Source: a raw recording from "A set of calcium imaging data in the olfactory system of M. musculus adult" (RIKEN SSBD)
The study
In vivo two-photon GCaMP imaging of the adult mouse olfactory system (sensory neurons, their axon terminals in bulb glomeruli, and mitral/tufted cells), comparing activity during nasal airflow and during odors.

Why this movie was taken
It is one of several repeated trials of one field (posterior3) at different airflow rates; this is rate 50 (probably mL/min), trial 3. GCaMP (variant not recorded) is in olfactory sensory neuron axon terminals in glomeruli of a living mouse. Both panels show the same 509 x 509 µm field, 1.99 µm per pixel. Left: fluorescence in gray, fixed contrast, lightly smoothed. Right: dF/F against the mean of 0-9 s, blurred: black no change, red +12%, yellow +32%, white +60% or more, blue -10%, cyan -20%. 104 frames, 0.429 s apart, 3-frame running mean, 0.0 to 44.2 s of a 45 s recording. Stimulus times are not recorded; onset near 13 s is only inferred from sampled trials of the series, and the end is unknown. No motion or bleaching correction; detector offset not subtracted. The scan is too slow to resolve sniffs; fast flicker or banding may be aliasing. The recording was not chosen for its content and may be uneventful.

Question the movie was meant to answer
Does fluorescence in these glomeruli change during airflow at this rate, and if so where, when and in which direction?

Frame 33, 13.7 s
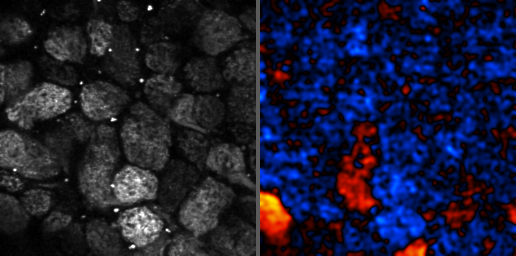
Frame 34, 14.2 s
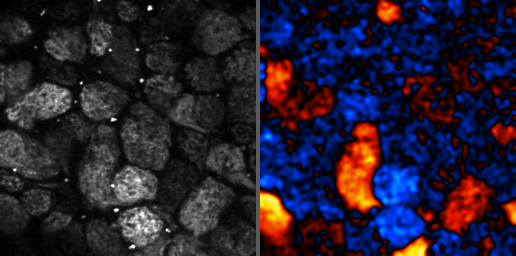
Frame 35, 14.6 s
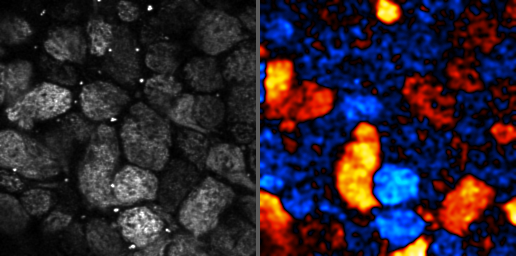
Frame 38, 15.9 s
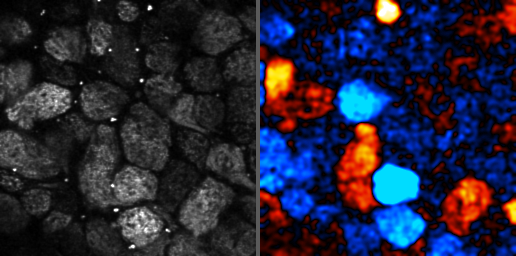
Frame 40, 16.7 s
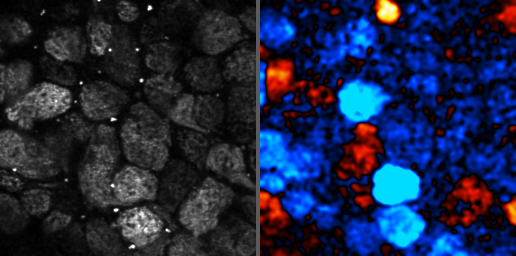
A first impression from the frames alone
Lower part leads and adapts, upper cap and middle patch peak and persist. Seen: at 13.7 s the lower part is more completely filled than the upper. By 14.6-15.0 s the upper half holds the strongest spots. From 15.9 s the lower half fades first, and at 17.6-21.5 s only a small top cap and a middle patch stay up, with a weak gap between them. Inference: what looks like one glomerulus may be two or three, or axons of one receptor may terminate in domains with different local inhibition. Light spreading from the suppressed neighbour could lower the adjoining lower part, but it explains the gap below the top cap poorly.

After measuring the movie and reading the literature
Two ends of one glomerulus fade differently
When air was blown through a mouse's nose, the upper part of one elongated patch of smell-nerve endings stayed bright longer than the lower part in 5 of 6 recordings (not in one at the strongest airflow), but the lower part's head start is mostly what the microscope's row-by-row scan would give, and whether the patch is one unit or several is untested.

First, what cannot be settled. Showing that this patch is one glomerulus with internal domains, or several units, needs a depth stack, an odor panel or receptor labels. None is in the dataset. The finding concerns one patch in one field.

What is seen is a repeatable difference in decay. After airflow begins the whole patch brightens, and then the lower half falls back sooner. The middle exceeds the lower half on the falling phase in 5 of 6 movies, by 0.076 to 0.149 in dF/F with row timing corrected, and during the later plateau in the same five. The sixth, at rate 300, shows no difference; its focal plane or position has changed, so that is a failure to repeat but not a clean test of rate. The top cap outlasts the middle in all four rate-50 trials, but not at rates 100 or 300.

The apparent head start of the lower half is seen in 4 of 4 rate-50 trials, at 0.03 to 0.20 s, where the row-by-row scan predicts about 0.07 s. Across twelve units the onset runs down the image in all six movies, supporting top-down scanning, though the run is up to twice as steep as predicted. I see no need for a biological lead, but cannot exclude a small one. The upper part's higher peak holds in 3 of 4 trials only.

Could processing have made this? The three-frame mean treats all pixels alike, so it blurs time but cannot make one region decay slower. Light smoothing mixes neighbouring pixels over a short distance; lower pixels more than 40 um from the suppressed neighbour still show the effect. The single image plane could, however, overlay units at different depths.

My leading reading, at about even odds, is more than one axon population in the outline: a dim strip sets off the cap, and resting brightness steps near the change in decay. Adding a suppressed component predicts held-out rate-50 trials better, 4 of 4. But a suppressed unit that does not touch the lower half serves as well as the one that does, the rate-300 fit is poor, and the late data do not clearly prefer a step over a gradient. Four other units also decay more slowly above, so a general gradient is a serious rival, as is locally different presynaptic inhibition.

The nearest paper opened, PMC6265328, already describes microdomains in mouse glomeruli, about 5% in OMP-GCaMP3 animals, attributed to mixed receptor input. Only the airflow decay difference in this one unit is left as new. The probable source paper could not be read.

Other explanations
1. General upper-to-lower gradient (depth tilt, neuropil, field-wide timing), about 20%. For: four other units also have slower upper parts (0.038-0.094, uncorrected; target 0.121), and onset runs down the field more steeply than the scan predicts. Against: quiet and strongly suppressed units show none.
2. One receptor population with local differences in presynaptic inhibition or calcium handling, about 20%. For: mid-minus-low follows the neighbour's suppression (r -0.71 to -0.78) and any suppressed trace fits. Against: optical or anatomical mixing predicts the same; no manipulation.
3. Sideways light from the suppressed neighbour, about 5%. Against: pixels >40 um away show as large a decay difference and the loss on its far side is flat with distance, -0.002 to -0.004.
4. Noise or motion, <5%: 5 of 6 movies and decay-map correlations 0.51-0.71 among those five.
5. For the lead only: row order plus noise, about 75%; a small true lead of a few hundredths of a second is not excluded.

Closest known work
Nearest: PMC6265328, passages opened. Two-photon imaging of mouse OSN terminals finds contiguous microdomains in one outlined glomerulus, attributed to co-innervation by different receptors' axons; 4.8% of glomeruli in OMP-GCaMP3 and OMP-spH heterozygous mice, 24.7% without OMP. Same: contiguous functional regions. Differs, and all that is left as new: here one unit's regions differ in decay during airflow, without odor tuning or receptor identity.
PMC8270923, passages opened: at least two presynaptic activity patterns per glomerulus, Xenopus larvae, odors.
PMC2645502, passages opened: mixed sensory innervation of mouse necklace glomeruli, anatomy.
PMC13116878, passages opened: airflow and basal activity differ between glomeruli.
PMC7335155, passages opened: mentions inhibitory responses in OSN glomeruli.
Wachowiak, Denk and Friedrich 2004 is cited; not found or read.

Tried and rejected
Biological lead of the lower part: not supported beyond scan order. Higher upper peak: 3 of 4, not established. Sideways halo: rejected. Light specifically from the adjacent suppressed unit as the second component: not supported, because a non-touching suppressed unit fits equally well; my earlier use of that fit as support for overlap is narrowed. Clustering: weak. Rate 300 as a clean test of flow rate: rejected, plane differs. First neighbour mask merged the suppressed field; its numbers are superseded. One search was refused at the limit.

